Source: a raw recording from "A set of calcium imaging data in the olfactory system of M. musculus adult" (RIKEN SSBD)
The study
In vivo two-photon GCaMP imaging of sensory neuron cell bodies, their axon terminals in olfactory bulb glomeruli, and mitral/tufted cells, comparing activity during nasal airflow and during odors at several dilutions.

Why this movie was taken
It is one trial of an odor series, filmed in the olfactory bulb of a living, tracheotomized mouse. GCaMP3 (brighter when calcium rises) reports mitral/tufted cells, inferred to be their dendrites in glomeruli. Odor: phenethylamine, 1:1000 (inferred from file name). Artificial sniffing, one cycle per 0.6 s (inferred). Stimulus times are not recorded; odor onset at about 55 s is inferred from other trials, offset unknown. Both panels show the same 509 x 509 µm field. Left: fluorescence, lightly smoothed. Right: dF/F against the 48-53 s mean; black no change, red to yellow to white increasing, blue to cyan decreasing. 88 frames, 0.429 s apart (3-frame running mean), 39.9-77.3 s of an 81 s recording. No motion or bleaching correction; sniffs are not resolved, and fast flicker or banding may be aliasing.

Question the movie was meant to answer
Does fluorescence change across the field around the inferred odor time, and if so where, when, in which direction and for how long?

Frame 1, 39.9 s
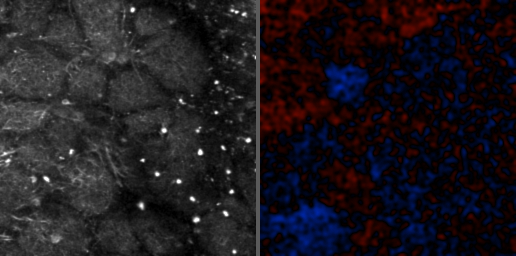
Mitral and tufted cells, the output neurons of the olfactory bulb, send apical dendrites into glomeruli, where they receive glutamate from sensory axons. In mice, each glomerulus generally collects axons expressing one odorant receptor, so it works as a separate input channel, tuned further by local periglomerular and short-axon cell inhibition. Here the rounded, finely mottled territories, roughly 60-120 µm wide and separated by darker gaps, are probably glomeruli filled with GCaMP3-labelled dendritic tufts. Thin processes converge between some of them, probably dendrites or their trunks. The small bright spots, concentrated on one side, cannot be identified from this frame.

The system is in its pre-odor state, about 15 s before the inferred phenethylamine onset, with artificial sniffing presumably already drawing air through the nose. Calcium is not uniform: one compact glomerulus and a larger territory near the lower edge sit 6-8% below their 48-53 s reference, while several neighbours are slightly above. Because the lower signal fills the compact glomerulus and stops near its borders, its dendrites probably share a dip in ongoing activity, whose speed one frame cannot show; drift remains possible. The experiment will ask whether odor excites or suppresses particular glomeruli beyond this restless baseline.

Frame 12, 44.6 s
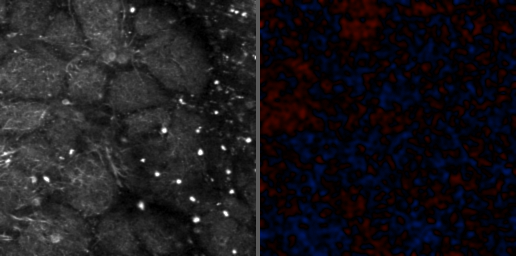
The glomerular tufts stay at rest, with only weak, brief fluctuations and no sustained response, about 10 s before the inferred odor onset. The lower-left corner territory that began below reference is back by 40.8 s. The compact glomerulus recovers in two steps: about half its deficit is gone within half a second, but it then stays roughly 2-3% low for most of the interval, with a slightly deeper dip at 41.6 s. A fast fluctuation therefore probably rides on a slower return. The round, filament-rich glomerulus in the lower part of the field dips by about 5% at 43.8 s and is largely back by 44.6 s.

Because these dips follow single glomeruli while the anatomy stays in place, they probably reflect shared input to all the dendrites of one glomerulus, such as airflow-driven sensory drive or local inhibition. Undersampled sniff rhythm could give the same flicker, so I would not count them as separate events. The elongated territory at the left edge stays slightly above reference, weakening at times, which fits slightly higher ongoing calcium or slow drift.

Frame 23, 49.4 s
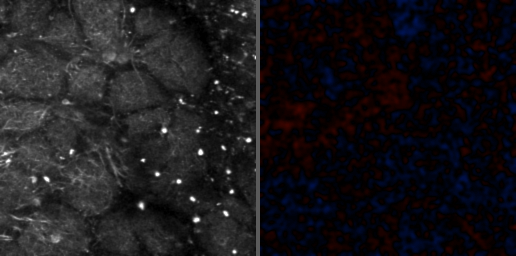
The glomerular tufts remain in their restless pre-odor state, and neighbouring glomeruli fluctuate independently. The filament-rich glomerulus dips again at 46.3-46.8 s, filling almost to its borders, while the territory beside it at the lower-left corner rises above reference. Both changes are gone by 47.6 s, when the corner territory is slightly low instead. Opposite signs in adjacent glomeruli argue against a whole-field brightness change, though local tissue movement remains possible.

In other work, mitral and tufted cells of different glomeruli respond at different sniff phases. Slow sampling of such rhythms could probably produce these alternating signs, so the repeat dip need not be a new inhibitory event. The elongated left-edge territory brightens at 46.3 s, nearly reaches reference at 48.5 s and is faintly up at 49.4 s, which weakens my slow-drift reading.

At 49.4 s a small glomerulus near the upper edge is faintly low and a central one faintly high. Quieter deviations now partly reflect entry into the reference window, rather than proven calming.

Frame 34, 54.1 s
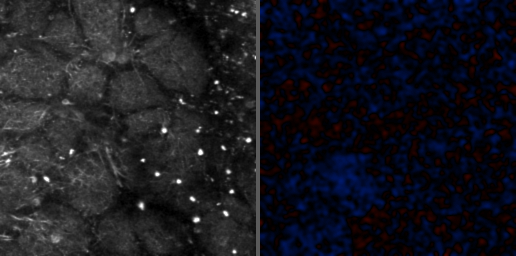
The glomeruli are still in their pre-odor state just before the inferred phenethylamine onset, with no lasting response to report. Single tufts keep fluctuating in turn. A small glomerulus beneath the elongated left-edge territory brightens across its whole area at 50.2 s and is back near reference by 51.1 s. The large glomerulus on the upper left rises at 51.9-52.4 s and has faded by 53.2 s.

The filament-rich glomerulus swings both ways: slightly low at 51.1 s, raised at 51.9 s, and clearly low at 54.1 s. Excursions in both directions fit alternating drive, probably undersampled sniff-locked activity, better than isolated bouts of inhibition. Its lower-left neighbour is also low at 54.1 s, so the opposite signs I described earlier are not a fixed relationship.

This latest dip resembles the earlier ones and slightly precedes the inferred onset, so I would not attribute it to odor unless it deepens or persists.

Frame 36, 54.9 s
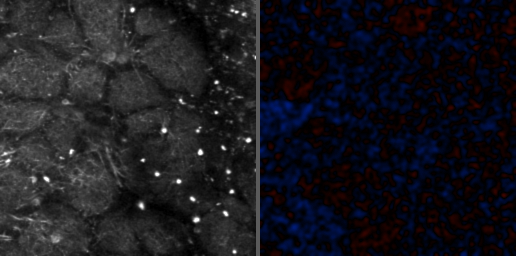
The glomeruli show no recognisable odor response as the inferred phenethylamine onset arrives; weak changes keep passing from one tuft to another. The filament-rich glomerulus did not deepen its dip: it is mostly back by 54.5 s and patchily above reference at 54.9 s, which supports reading that dip as part of its ongoing swings rather than odor-evoked suppression.

At 54.9 s the elongated left-edge glomerulus falls below reference with a sharp lower border, so its dendrites probably lost shared drive together. The small glomerulus near the upper edge rises at the same moment. The lower-left territory is low again after nearly recovering at 54.5 s, while its neighbour along the bottom edge stays faintly raised throughout.

These changes are as small as the earlier flicker. The running mean also blends in the next sample, so a beginning odor effect cannot be excluded; persistence over several seconds would be the useful test.

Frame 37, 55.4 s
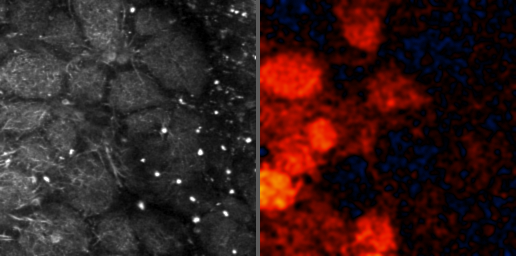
Odor-driven excitation has probably begun: within one frame, calcium rises together in several glomeruli, far beyond the earlier flicker and close to the inferred phenethylamine onset. The glomerulus at the lower left edge responds most strongly, by almost 40%, closely followed by the small one beneath the elongated left-edge territory, the large upper-left glomerulus and one at the bottom edge. The elongated territory reverses its dip to about 19% above reference, and the top-edge, central and lower-left corner glomeruli rise by about 13-16%.

The signal fills whole tufts and brightens them in the fluorescence too, as expected if activated sensory axons release glutamate onto all the mitral and tufted dendrites of a glomerulus. Selectivity is clear: the compact glomerulus beside the upper-left responder and the filament-rich one stay near reference, with no sign yet of inhibition. Several receptor channels are probably recruited by this fairly concentrated odor. Each frame averages its own sample with the one before and the one after. Because 54.9 s was still flat, this rise belongs almost entirely to the sample at 55.8 s, so the underlying step is later and about three times larger than it looks here.

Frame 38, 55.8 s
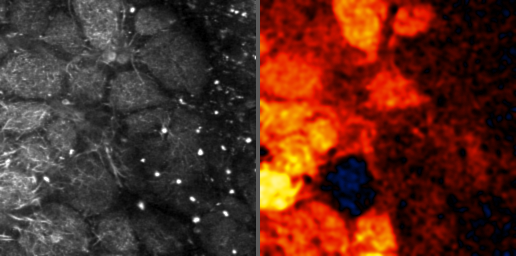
The odor response strengthens and spreads into the upper field, with mitral and tufted dendrites of different glomeruli recruited on slightly different schedules. The lower-left-edge glomerulus remains strongest, near 80%, while the elongated territory now overtakes the large upper-left glomerulus, which gains little. Along the left and bottom edges, including the lower-left corner territory already rising at 55.4 s, much of this growth is what one abrupt step would give after averaging over neighbouring samples. The top-edge glomerulus roughly triples, and the small upper-edge glomerulus and the upper-left corner tuft rise for the first time. These staggered starts, about one sample apart and so within roughly a sniff, probably reflect differences in receptor affinity, sensory drive and local inhibition.

The filament-rich glomerulus goes the other way, falling slightly below reference almost to its borders while its neighbours rise. Lateral inhibition, or reduced ongoing sensory input, could do this, but it dipped similarly before odor, so persistence must decide. Out-of-focus light from active neighbours could hide part of a decrease.

Thin processes beside the small left-hand responder also brighten, probably dendrites carrying calcium signals outside the tufts. The compact glomerulus and the large upper-right one rise only faintly, so recruitment is broad but still selective.

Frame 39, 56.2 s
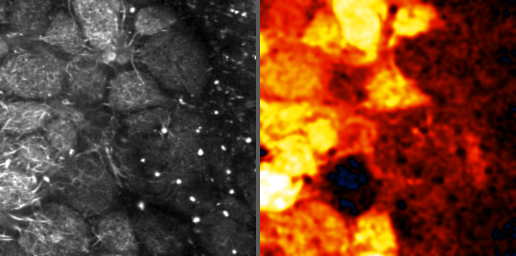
The odor response keeps building, but the gain has moved to the upper field, where later glomeruli are catching up with the early left-hand responders. The top-edge glomerulus, its small upper-edge neighbour and the central one climb steeply. A tuft between the top-edge and large upper-left glomeruli, barely distinct at 55.8 s, is now clearly recruited. The large upper-left glomerulus and lower-left corner territory gain little, so this is not uniform scaling. These later channels probably need another sniff or more accumulated odor to be driven strongly, or escape local inhibition more slowly.

The compact glomerulus stays weak although active tufts nearly surround it, as does the large upper-right one, so selectivity survives the spread. A thin process running from the small upper-edge glomerulus toward the central one also brightens, probably a dendrite.

The filament-rich glomerulus is only patchily below reference now. Its dip is easing rather than deepening, which weakens the case for sustained inhibition, although scattered light from its neighbours could mask it.

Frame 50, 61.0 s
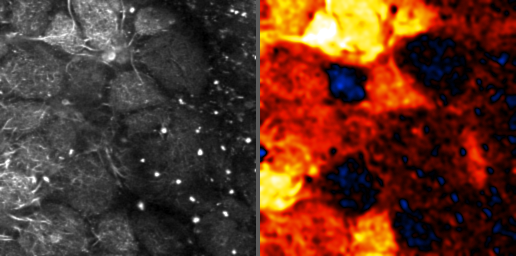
The odor response is now sorting glomeruli into sustained, fading and suppressed channels. The central glomerulus peaks near 57.1 s and falls to about half by 61.0 s. The elongated left-edge territory and the small tuft beneath it lose about half their rise by 58.0 s and more than two-thirds by 61.0 s. The late-recruited tuft beside the top-edge glomerulus becomes the strongest by 57.1 s and stays high to 61.0 s, the top-edge glomerulus loses about a quarter, and the upper-left corner tuft climbs slowly. Sensory adaptation and local inhibition probably differ between channels; odor offset is unknown, but one cannot by itself explain such mixed timing.

The compact glomerulus goes from brief excitation to suppression. Its rise, up to 17% at 56.2 s, is almost gone by 57.1 s while its neighbours are at their peak; it is below reference by 57.5 s and then stays about 5-7% low. Scattered light would have lasted as long as the neighbours' response, so the excitation was probably its own, then overtaken by inhibition or loss of sensory input. In other work, mitral and tufted suppression nearly always came with reduced glutamate input (PMC8059884), which favours the second.

The large upper-right glomerulus has the same brief rise but only returns to reference. The filament-rich one stays about 4% low, no deeper than its pre-odor dips, so neither counts as clear suppression yet.

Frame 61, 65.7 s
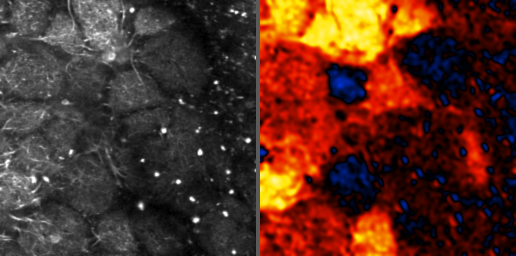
The odor response has settled into a slowly declining plateau about 10 s after the inferred onset, although one channel is still growing. The late-recruited tuft declines most clearly, from about 130% to 90%, until it matches the top-edge glomerulus, which barely changes. The lower-left-edge, central and bottom-edge glomeruli ease; the large upper-left one holds a modest rise. The upper-left corner tuft goes against this trend and climbs from 60% to about 70%, so drive to it is probably facilitating rather than adapting. GCaMP3 in mouse glomeruli is a slow, saturating integrator (PMC4429559), so it smooths these changes, but tufts that stay bright for 10 s are probably still being driven, with sensory adaptation or local inhibition trimming some channels. No synchronous collapse marks odor offset.

The compact glomerulus stays steadily suppressed, about 7-10% below reference. The large upper-right one is only 1-3% low. The filament-rich glomerulus deepens slightly at 61.8 s, is shallower at 64.0 s and averages about 4% low. That persistence hints at weak suppression, but the size is no larger than its pre-odor swings, so slow drift remains a fair alternative. The faint decrease beside the bottom-edge glomerulus comes and goes, so I would not count it as suppression.

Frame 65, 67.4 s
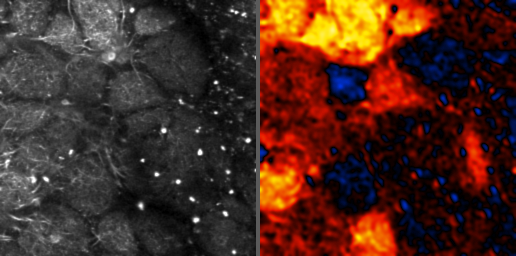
The odor response is beginning to weaken, mainly on the left, where glomeruli that were recruited early lose calcium faster than the later upper-field responders. The lower-left-edge glomerulus wavers around 70% until 66.6 s, then falls to about 50%, most clearly between 67.0 and 67.4 s. The modest rise in the large upper-left glomerulus fades over the same second, as do the elongated territory, the small tuft beneath it and the lower-left corner territory, each losing roughly a third to a half. The top-edge cluster eases by less than a fifth, and the bottom-edge tuft only slightly.

The compact glomerulus stays just as suppressed, which argues against a general loss of brightness. Stronger adaptation or local inhibition in these left-hand channels could explain the decline. So could falling odor concentration, if their receptors have lower affinity and lose drive first; one more sample or two should show whether this is the start of odor offset.

The filament-rich glomerulus becomes shallow and patchy by 67.0 s but is slightly lower again at 67.4 s, so its weak decrease continues to fluctuate.

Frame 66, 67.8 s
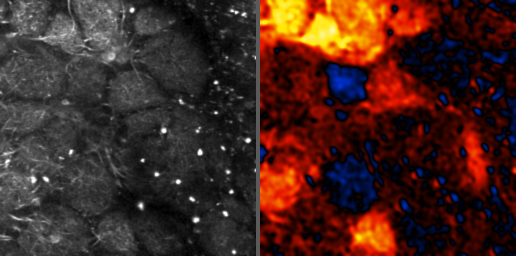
The odor response is now winding down in more channels, and the decline has reached the upper field, while two tufts gain. The lower-left-edge glomerulus keeps falling steeply, and the large upper-left one approaches its pre-odor level. The small upper-edge glomerulus, fairly steady until now, drops from about 54% to 32% across its whole tuft, and the top-edge glomerulus begins to lose calcium. The late-recruited tuft and its upper-left corner neighbour move the other way, each rising by about 10 percentage points, and the central one changes little.

Loss across separate channels within about a second fits falling sensory drive, probably early odor offset, better than adaptation confined to the left-hand channels. The tufts that gain probably do more than retain odor on higher-affinity receptors: they may be released from inhibition driven by the channels now falling, or from receptor saturation or antagonism.

The weak decreases are not lifting uniformly: the large upper-right glomerulus becomes patchier and closer to reference, while the compact one is slightly lower and the filament-rich one fills in again. Inhibition or reduced tonic input probably persists in the compact glomerulus, although less scattered light from fading neighbours could also make these decreases look fuller.

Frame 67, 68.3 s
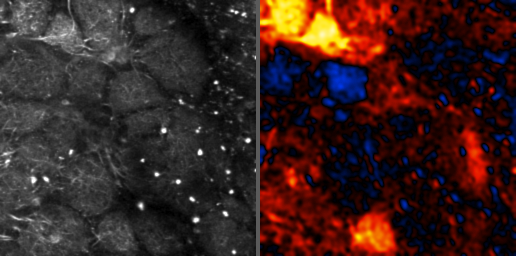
The odor drive is probably now being withdrawn, and the mitral and tufted dendrites of different glomeruli lose it at very different rates. The lower-left-edge glomerulus drops from about 36% to 15% in one frame, completing most of a collapse that began after 67.0 s, apart from a small focus over one of the unidentified bright spots. The top-edge glomerulus loses more than half of what remained, and the small upper-edge and central tufts fade too, whereas the lower-left corner territory hardly changes. This supports odor offset over local adaptation. The late-recruited tuft and its upper-left corner neighbour keep their recent gain and the bottom-edge glomerulus holds, perhaps through higher-affinity receptors or release from inhibition. A thin process rising from the late-recruited tuft, probably one of its dendrites, now stands out beside the fading top-edge glomerulus.

The large upper-left glomerulus crosses below reference, mostly in its left part. Adapted sensory axons or unmasked inhibition could cause this undershoot, but it must persist to count. The compact glomerulus deepens to about 14% below reference as its excited neighbours fade; less scattered light may contribute. The filament-rich one turns shallow and patchy and is back near reference.

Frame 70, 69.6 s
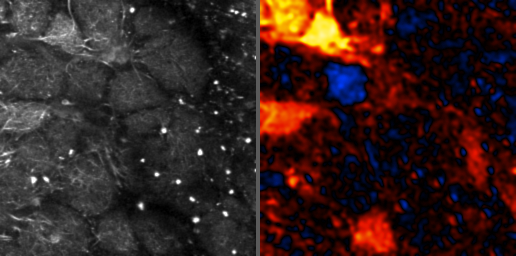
The elongated left-edge glomerulus gains calcium anew just as odor drive fades elsewhere, probably an off response. Its calcium, near reference at 68.3 s, rises across the tuft by 68.7 s and keeps climbing, through about 33% at 69.1 s to 41% at 69.6 s, while its filamentous dendrites brighten in the fluorescence. The rise far exceeds its pre-odor flicker and keeps a sharp lower border, so whole-field drift is unlikely. This channel had lost most of its early response while odor persisted; release from local inhibition could unmask it, as could sensory axons recovering from saturation or adaptation as concentration falls. In other work, some mouse mitral and tufted cells respond selectively to decreases in odor concentration (PMC6397952).

Meanwhile, the top-edge glomerulus levels off near 18%, far below its peak but still above its pre-odor level, the small upper-edge one dips slightly below it, and the central and bottom-edge tufts weaken. The late-recruited tuft holds and its corner neighbour eases. The large upper-left glomerulus's undershoot has nearly gone by 69.6 s, so it was transient. Suppression persists in the compact glomerulus, about 15% below reference, whereas the filament-rich one stays patchy near reference.

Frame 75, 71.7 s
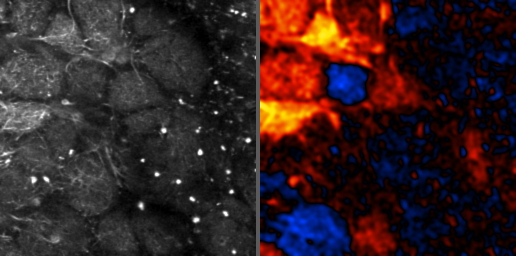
Removal of odor drive now splits glomeruli in opposite directions, with off-like excitation in some and a delayed undershoot in another. The elongated left-edge tuft climbs until about 70.4 s and then holds, and a curved process beside it, probably a dendrite, brightens too. The large upper-left glomerulus joins later, rising steadily from 70.0 s across its whole territory and in the fluorescence. The fading central glomerulus also regains a little calcium, so the rebound spans several channels, probably through release from inhibition or sensory axons recovering from adaptation.

The lower-left corner territory, excited during odor, goes the other way: patchily low at 70.4 s, it is low almost throughout by 70.9 s and deepens to 71.3 s. Delayed inhibition or depressed sensory input could cause this; its size and persistence exceed the pre-odor dips.

The late-recruited, upper-left corner and bottom-edge tufts decay slowly. The compact glomerulus stays suppressed beside rising neighbours, so its inhibition or lost tonic drive outlasts the main response, whereas the filament-rich one remains near reference.

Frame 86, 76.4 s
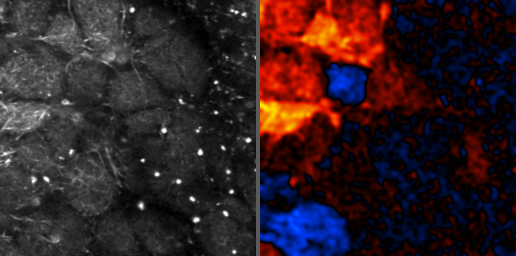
Eight seconds or so after odor drive began to fall, the glomerular network has not reset: it holds a slow after-state of rebound and suppression. The large upper-left glomerulus keeps its renewed rise at roughly 20-30%, while the elongated left-edge tuft stays near 60-70% until about 75 s and then wavers slightly lower. The top-edge glomerulus, which never fully returned to reference, creeps up from about 18% to 25%, too little to call a strong rebound. GCaMP3 itself recovers slowly, but other tufts in this field lost most of their signal within about two seconds at offset, so continued firing is the likelier cause. Lingering odor in the mucus, recovering sensory axons or reduced inhibition probably sustains it.

The late-recruited tuft keeps decaying, to about 50%, and the bottom-edge glomerulus is near reference by 73.4 s. The lower-left corner territory instead deepens and fills in its undershoot to about 17% below reference, confirming that this was no brief dip. The once-strongest lower-left-edge glomerulus stays within a few percent of reference. The compact glomerulus remains suppressed within sharp borders, about 15% low, suggesting lasting inhibition or lost tonic drive, although slow drift could contribute.

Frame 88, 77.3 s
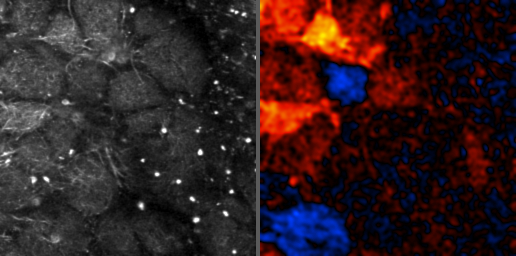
The off-like rebound is probably weakening in the two left-hand channels where it was clearest. The large upper-left glomerulus loses about half its rise, mostly between 76.9 and 77.3 s, and dims in the fluorescence too. The elongated left-edge tuft falls from 59% to 39%, again mainly in the last frame, but stays well above reference. Waning sensory drive or returning inhibition could explain this. The last frame averages fewer samples, so it flickers more, and one large step cannot separate lasting decay from ongoing fluctuation.

The loss is not general: the late-recruited tuft regains a little calcium, so its decay has at least paused, while the central glomerulus and the small tuft beneath the elongated one do not measurably change. The compact glomerulus and lower-left corner territory stay suppressed, the latter slightly shallower and patchier, and the lower-left-edge glomerulus remains near reference.

The movie thus ends with the network still altered about 9 s after odor drive began to fall. Persistent excitation and suppression probably reflect residual odor and slow circuit recovery; uncorrected drift could add to the weaker offsets.

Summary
Each glomerulus pools sensory axons that generally carry one odorant receptor and excite mitral and tufted dendrites, while local interneurons adjust the output. From 39.9 to 54.9 s, single tufts fluctuate weakly in both directions; in several the flicker repeats about every 1.5 s, as a 0.6 s sniff would when sampled every 0.43 s. At 55.4 s several glomeruli rise together. Because frames are averaged, the underlying step falls near 55.8 s: left-hand tufts jump almost at once, and upper-field ones catch up by about 57 s. The compact glomerulus is briefly excited and then falls below reference from 57.5 s. By 61.0 s some channels hold, the elongated left-edge tuft has lost about two-thirds of its rise, and the upper-left corner tuft is still climbing. Receptor affinity, adaptation, changing glutamate input and local inhibition probably produce this sorting. From about 67.4 s drive falls: by 68.3 s the lower-left-edge response has mostly collapsed, while the late-recruited and upper-left corner tufts gain a little. The elongated tuft rebounds from 68.7 s, then the large upper-left glomerulus from 70.0 s. The lower-left corner territory sinks below reference from about 70.4 s. At 77.3 s the network has still not reset.

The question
Yes. Fluorescence changes strongly, glomerulus by glomerulus, close to the inferred onset. Increases appear at 55.4 s, spread through 56.2 s and remain widespread at 61.0 s; most fall between 67.0 and 69.6 s, giving roughly 12 s of main response. The compact glomerulus decreases from about 57.5 s to the end, by 5-10% during the response and about 15% afterwards. Decreases of a few percent in the filament-rich and large upper-right glomeruli are too close to baseline fluctuation or drift to count. Rebounds and late undershoots persist at 77.3 s. Two other trials of the same field and odor show the same onset, offset, rebounds, compact suppression and corner undershoot, so these follow the trial schedule rather than chance drift. Duration is answered only partly: stimulus times are unrecorded, recovery is incomplete, and without an air-only trial the odor itself is not proven to cause each change.

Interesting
1. The elongated left-edge tuft responds early, loses about half its rise by 58.0 s and rebounds from 68.7 s. This could be release from inhibition, or sensory axons recovering from saturation. The rebound is clear and recurs in the other two trials; its cause is uncertain. Imaging axon terminals in the same glomerulus across dilutions, with and without GABA receptor blockers, would separate these.

2. The compact glomerulus is excited for about a second, then suppressed among excited neighbours, and deepens as they fade; the lower-left corner territory goes from excited to suppressed. This suggests glomerulus-specific inhibition or lost sensory drive. In other work mitral and tufted suppression nearly always came with reduced glutamate input (PMC8059884), which favours the latter. I am fairly sure of the decreases, not of their cause. Air-only controls and presynaptic imaging would test it.

3. A narrow strip among the bright spots, away from the distinct tufts, rises with the odor by 55.8-56.2 s, stays near 25% until about 68 s and fades to about 10% by 77.3 s. It might be a dendrite or the edge of a deeper glomerulus; I am unsure. A z-stack with sparse labelling and imaging at several depths would identify it.

